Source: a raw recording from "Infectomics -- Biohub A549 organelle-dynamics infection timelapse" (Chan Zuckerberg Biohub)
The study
Live A549 human lung adenocarcinoma cells carrying fluorescent reporters are imaged in 3D over time on Mantis, a label-free and light-sheet microscope, with or without virus, to record organelle dynamics during infection. With this marker there are 16 Zika fields (well B3) and 4 uninfected fields (well A3).

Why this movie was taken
It is one field of the Zika set (MOI 5), not chosen for what it shows. Left: fluorescence, green = TOMM20 (mitochondria; inferred from the plate name and signal pattern, as the archive labels every well G3BP1), magenta = pAL17, a viral infection reporter. From general knowledge, not the record, such sensors are anchored in the endoplasmic reticulum and move into the nucleus once cut by the viral protease. Right: label-free phase, one plane, same field. 67 frames, 30 min apart, 3 to 36 h after infection (taking the archive's hours post perturbation as the first frame); 0.227 µm per pixel. Fluorescence is a projection that may not span the full cell depth, at gamma 0.7; bright parts can saturate. Bleaching, drift and focus are uncorrected. Fields of one well may overlap.

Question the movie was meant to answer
Do reporter location, mitochondria and cell shape change over time after Zika virus is added, and if so in which cells and when?

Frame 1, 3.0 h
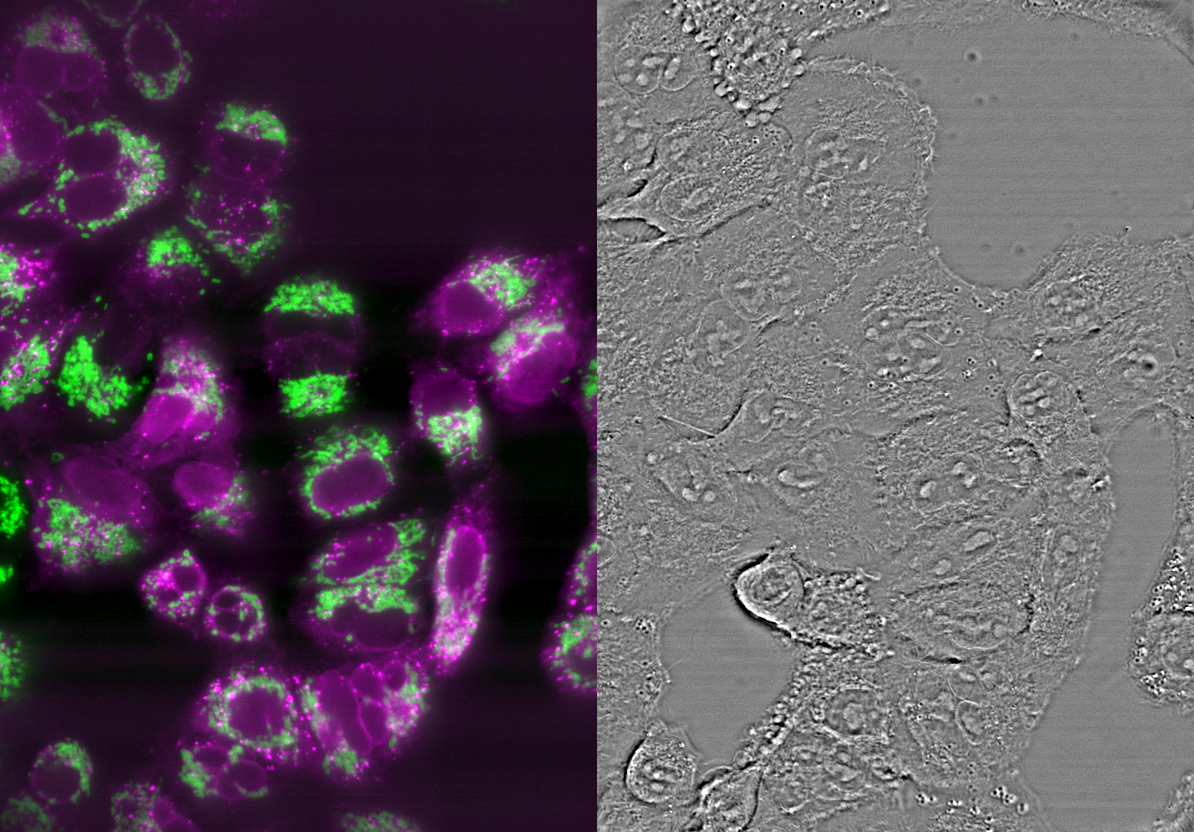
These are A549 lung epithelial cells growing as a spread, partly confluent sheet with cell-free gaps. Zika virus enters by endocytosis and releases an RNA genome that is translated at the ER into one polyprotein, which the viral NS2B-NS3 protease and host enzymes cut apart. The pAL17 reporter presumably sits on that same ER membrane until the viral protease frees it to enter the nucleus, a design proven for another flavivirus reporter (PMC9640912), so its relocation would report viral protein production in each cell. TOMM20, in the mitochondrial outer membrane, shows whether the mitochondrial network holds its shape meanwhile.

At 3 h most cells look healthy: they lie flat, with smooth or lobed nuclei and distinct nucleoli in phase, and mitochondria gathered as short tubules and grains around the nucleus or capping one or both sides. pAL17 outlines several nuclei, as expected for a protein in the ER-continuous nuclear envelope, and also forms cytoplasmic puncta, perhaps endosomes or lysosomes. Its level varies widely between cells, and some nuclei already carry diffuse signal. This early, that is probably baseline leakage or ER above and below the nucleus, so later infection must be judged as a rise within each cell. Two small, compact cells beside a gap are already rounded up, with mitochondria ringing clear spaces, and a cell at the top edge already bears a fringe of refractile blebs; neither cause is known.

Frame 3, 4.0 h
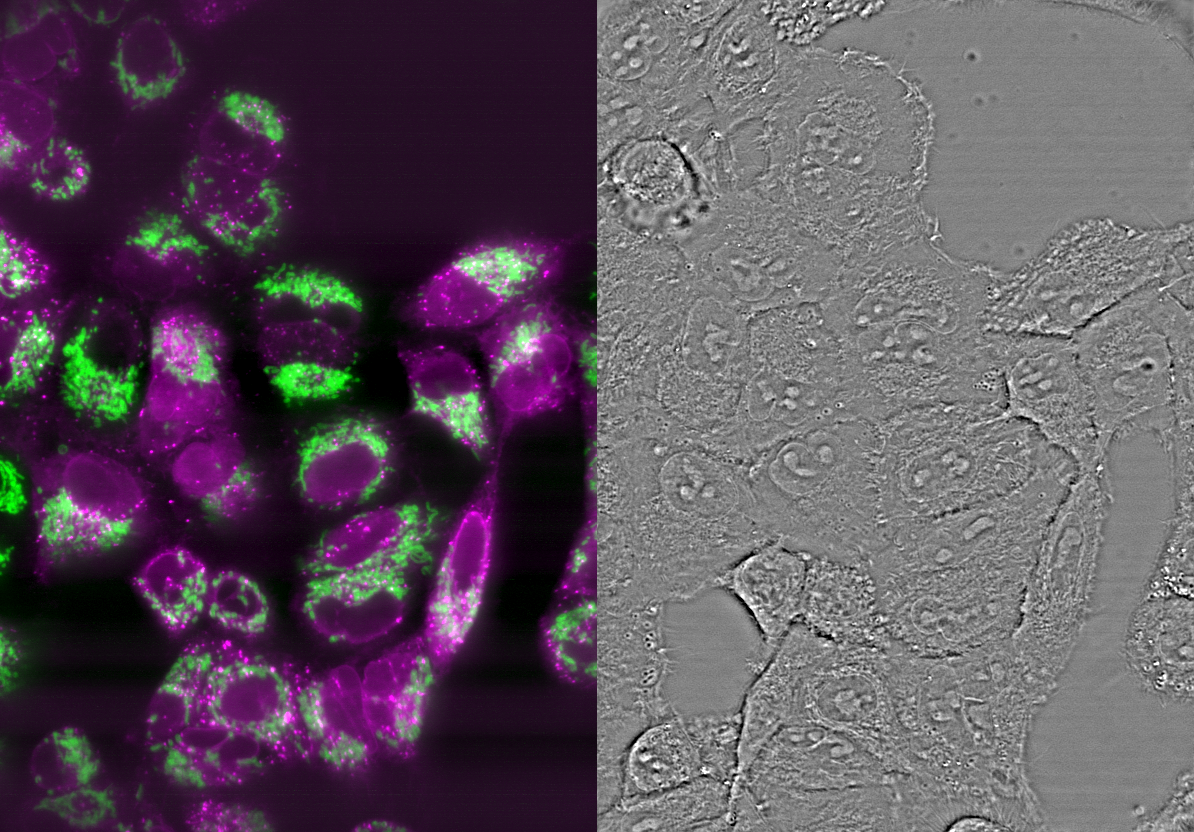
Infection has not yet clearly marked any cell: pAL17 keeps its cell-to-cell differences in nuclear level, with no nucleus gaining signal convincingly, and TOMM20 still shows tubules and grains in perinuclear caps. That fits an early stage, when little viral protease has probably accumulated, though the reporter's sensitivity is unknown.

The main change is in one large cell in the upper left, apparently with two nuclei at 3 h. By 3.5 h it had pulled into a sphere, leaving fine retraction fibres, its mitochondria scattered through it and the nuclear outlines no longer clear. At 4 h it is smaller, with bleb-like bodies beside it. Rounding suits mitotic entry; the shrinkage and blebs could instead mean death. Whether two daughters or a shrunken remnant follows will decide.

Cells along the right-hand gap are narrowing and pulling apart at their borders, while one beside the lower gap stretches out, probably ordinary contraction and migration. The two compact cells remain small but look less rounded; they may be recent daughters.

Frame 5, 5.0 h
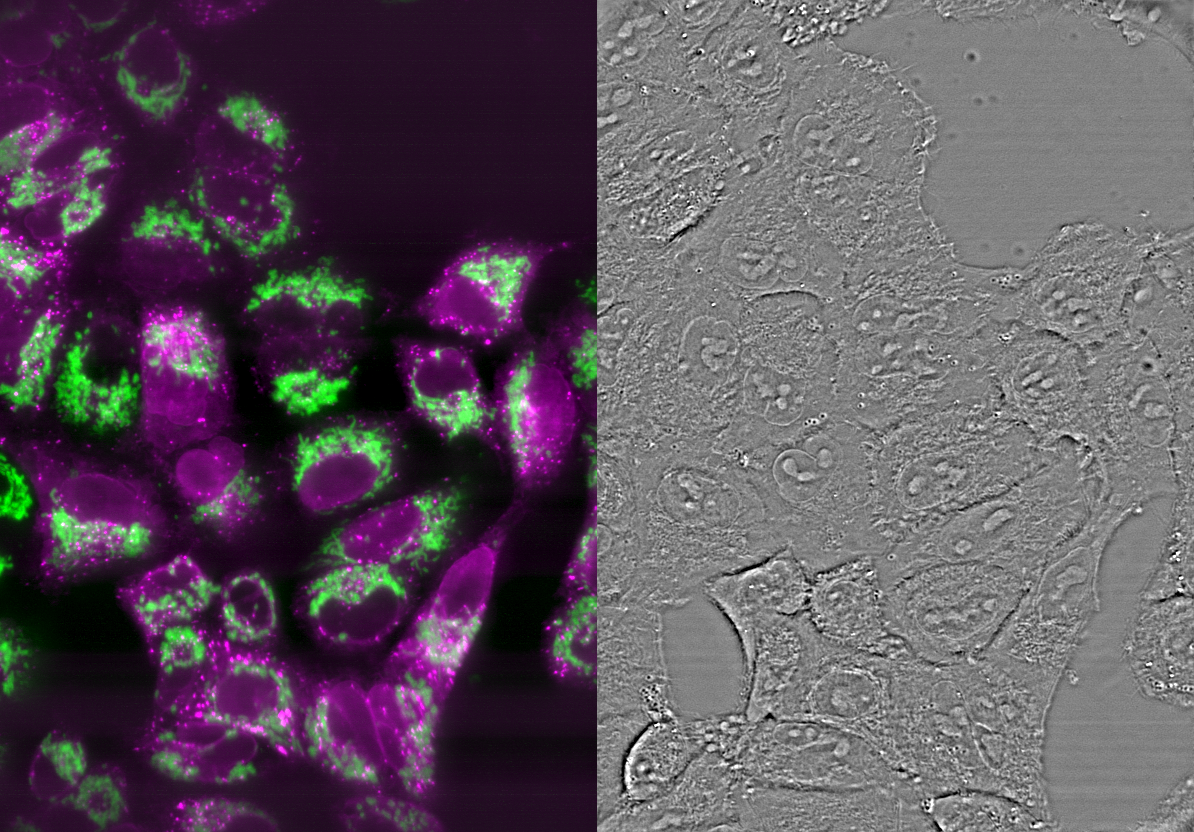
The cell that rounded up in the upper left has spread again, so death now looks unlikely. By 4.5 h the sphere had lowered into a rough patch, and by 5 h it is flatter, with mitochondria in several separate clusters, one ringing a clear space that is probably a nucleus. That fits exit from mitosis, with the earlier bleb-like bodies being the cortical blebbing common at division. I cannot see a clear border between two daughters.

The sheet is also knitting back together: cells along the right-hand gap, which had narrowed, now lie flatter against their neighbours and have filled its upper end, while cells beside the lower gap push into it. The earlier pulling apart was transient.

One spindle-shaped cell on the right-hand gap may be the first infection candidate. Its pAL17 went from a nuclear rim to a more even nuclear fill, but the cell changed shape meanwhile, so overlying ER could explain it. Elsewhere nuclear pAL17 shows no convincing rise, and TOMM20 still marks tubular and granular perinuclear networks.

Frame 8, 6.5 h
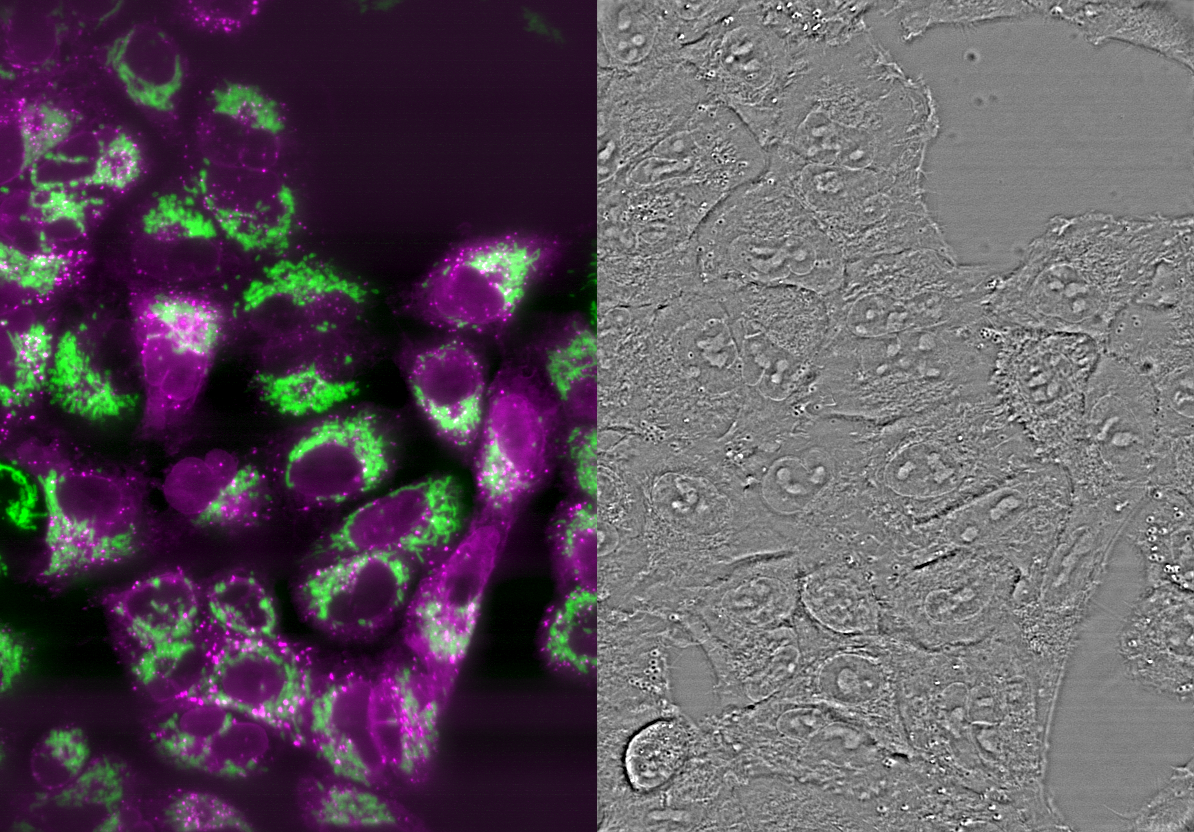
At 6.5 h the cells still show no convincing sign of viral protease activity, and spreading and repair of the sheet dominate. The compact cells beside the lower gap are flattening. By 6.5 h phase shows their nuclei more clearly, mitochondria that had ringed a small clear space form a looser ring around the nucleus, and the gap has shrunk sharply. This fits their being recent daughters, though I did not see them divide.

The spindle-shaped candidate on the right-hand gap now looks weaker: as it stretches, pAL17 spreads along the whole cell body and its nucleus stands out less, the opposite of progressive nuclear accumulation. The cell with a bright, lobed nucleus also gains no clear nuclear signal, so that level is probably baseline.

In the upper-left cell that had rounded up, mitochondrial clusters are now joined by thin strands, consistent with respreading; two daughters remain unresolved. Near the lower-left edge, one cell stays rounded throughout, from mitosis, poor attachment or early death. Elsewhere, TOMM20 shows no network collapse.

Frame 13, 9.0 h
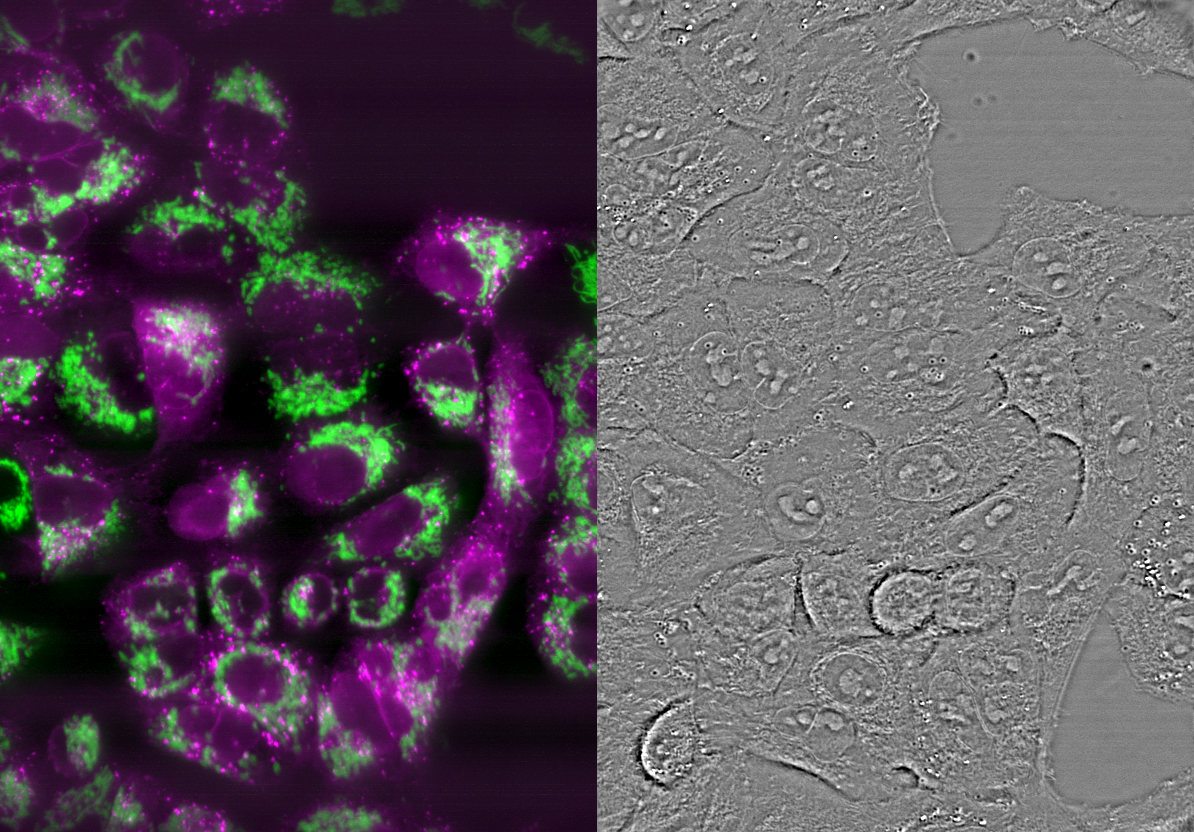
One cell in the lower centre completes a division, so at least this cell still has a working cell cycle 9 h after virus addition. It pulls in at 7 h and is a sphere by 7.5 h, with mitochondria ringing a clear centre, as expected when the spindle and chromosomes exclude organelles. Its surface turns rough and blebbed at 8 h, and two rounded daughters sit side by side by 8.5 h. Each inherits mitochondria, and by 9 h one is flattening faster. This sequence strengthens the mitotic reading of the earlier upper-left cell, whose mitochondria have now opened out of their tight ring. It does not show whether the dividing cell is infected.

Neighbours have closed the small lower-left gap. The spindle-shaped cell keeps elongating, its mitochondria strung alongside the nucleus. Nuclear pAL17 still shows no convincing sustained rise, including in the lobed-nucleus cell, where the mitochondria pack into a tighter cap. Protease activity, if present, remains undetected.

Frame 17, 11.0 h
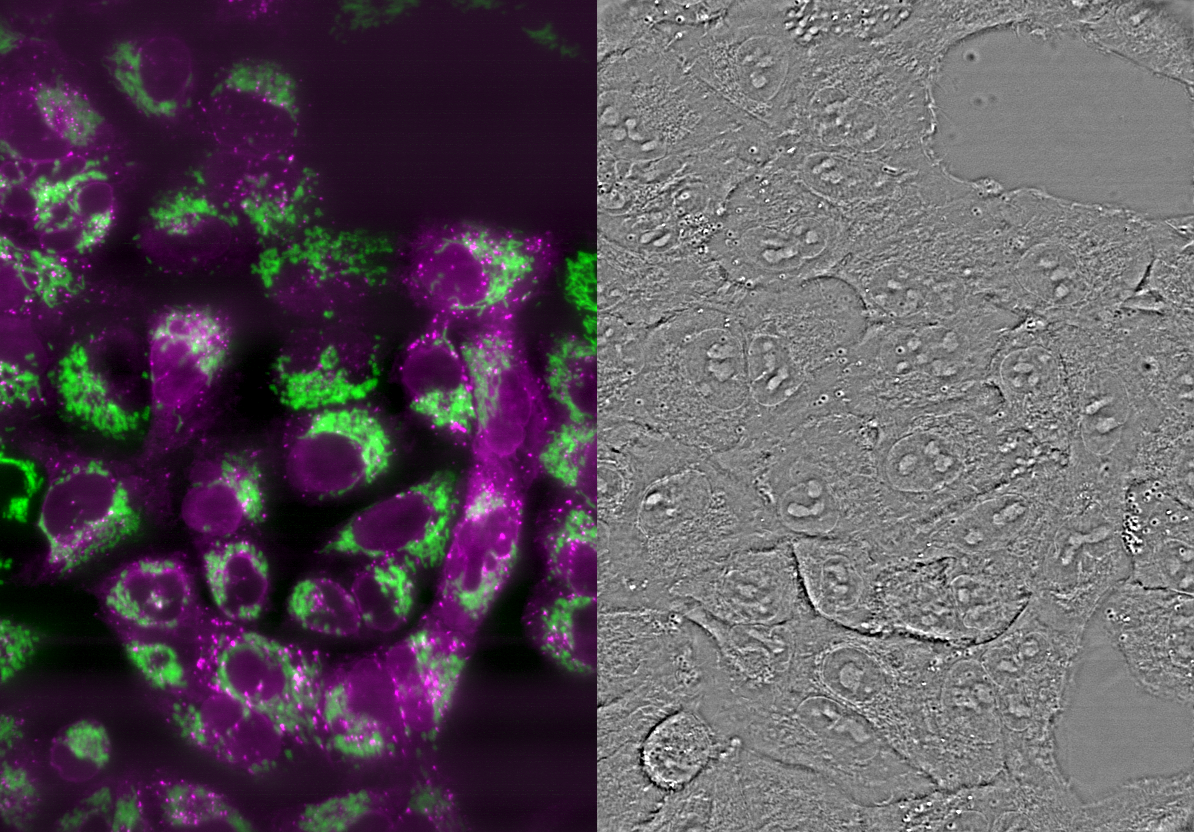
The new sister cells are returning to interphase. Their tight mitochondrial rings open from 9.5 h into one-sided perinuclear caps, pAL17 outlines their nuclei more clearly, and phase shows them flattening, with nucleoli visible in at least one by 11 h. The slower sister has largely caught up, so division ended in two attached cells.

Migration goes on as the sheet fills the narrow lower tongue of the upper-right gap by 11 h. The lower-left rounded cell stays round without dividing in view, making an ordinary mitosis unlikely; poor attachment or injury fits better.

pAL17 still gives no sustained nuclear rise. In the cell with the bright, lobed nucleus, the nucleus rounds up and its signal falls rather than builds, supporting shape or overlying ER as the source. In the wedge-shaped cell left of centre, mitochondria frame one or more clear pockets beside the nucleus from 10 h. These may be vacuoles or nuclear lobes, and two hours is too short to call them infection-related.

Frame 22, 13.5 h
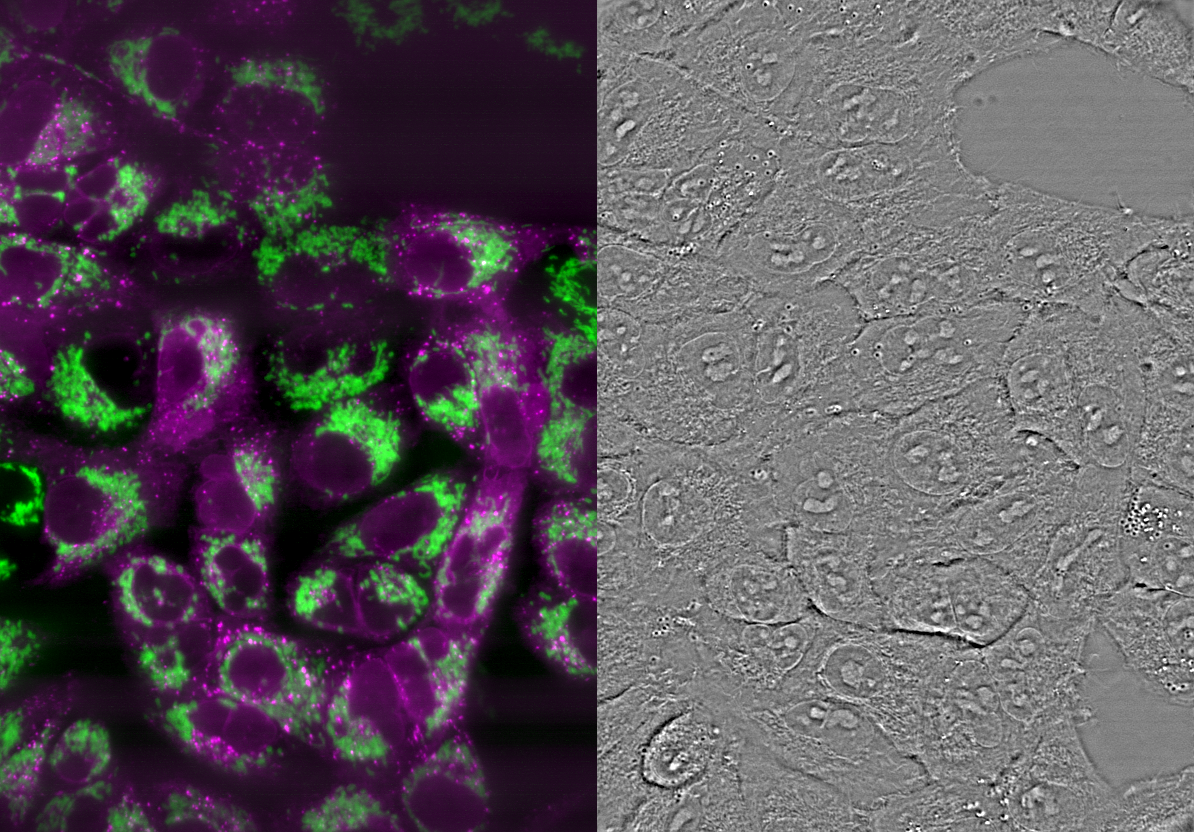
The young sisters are settling into a compact interphase pair. From about 12 h pAL17 marks a straight seam where they press together, with mitochondria lying mostly on their outer sides, and by 13.5 h phase also shows a line between them, so they stay closely attached.

The lower-left cell stays rounded. Its sharp edge softens from 12 h and its mitochondria open from a tight cap to surround the nucleus, but it does not flatten, so neither attachment nor injury is settled. Cells around both remaining gaps keep advancing into them.

There is still no sustained nuclear pAL17 rise. In the spindle-shaped cell the reporter remains mostly outside the nucleus, which stands out as a darker area. The wedge-shaped cell widens and its nucleus becomes clearer; the small pocket above it is rimmed by pAL17 like the nuclear envelope, so it is probably a nuclear lobe rather than a vacuole. The same rims, with nucleoli inside several of them, show that the compartments framed by mitochondrial strands in the upper left are nuclear lobes. From 12.5 h they form two groups, probably the two daughters of the cell that rounded at 3.5 h, each with a multilobed nucleus. Such nuclei often follow faulty chromosome segregation, and the mother's two nuclei were there from the start, so Zika need not be involved.

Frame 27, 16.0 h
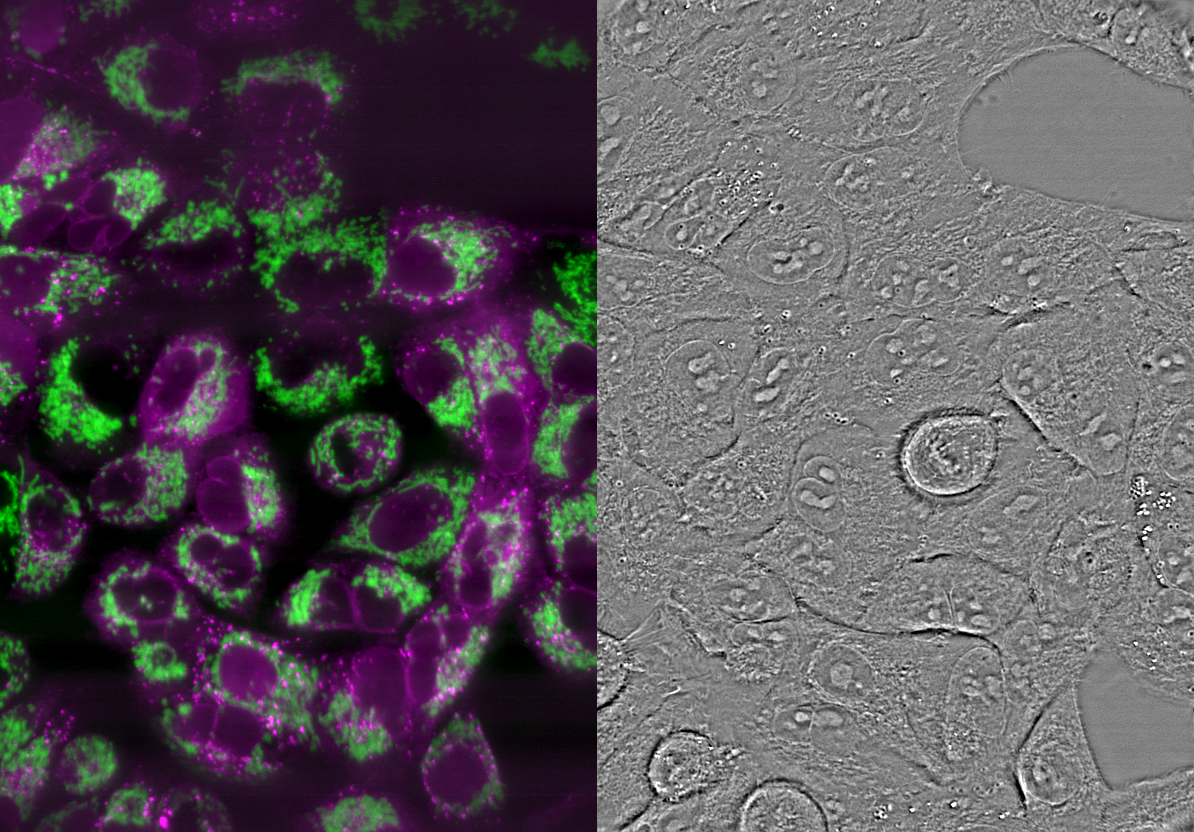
Two more cells enter mitosis, so 16 h after virus addition these cells still pass into division. The cell left of centre pulls away from its neighbours at 14.5 h without becoming a full sphere. Its mitochondria scatter along a tapering arm, and pAL17 fades from the nuclear region, as expected if the nuclear envelope opens. By 15.5 h two small daughters have separated, and by 16 h both are spreading around distinct nuclei, so this division is fast.

A second cell, right of it, retracts to a polygon at 15.5 h and is a sphere at 16 h, its mitochondrial cap redistributed into a ring. Its nuclear pAL17 also fades, suggesting that part of this baseline signal is soluble reporter inside nuclei, though ER rearrangement could do the same.

One nucleus at the upper-left edge may be the first to gain reporter. It was level with its cytoplasm until about 13.5 h, then fills evenly and stands clearly above it by 15 to 16 h while the cytoplasm stays the same, the pattern expected of cleaved reporter entering the nucleus. It is still dim, and no other nucleus shows a convincing rise. The lower-left cell is still rounded at 16 h. Another rounded cell beside it is cut off by the field edge.

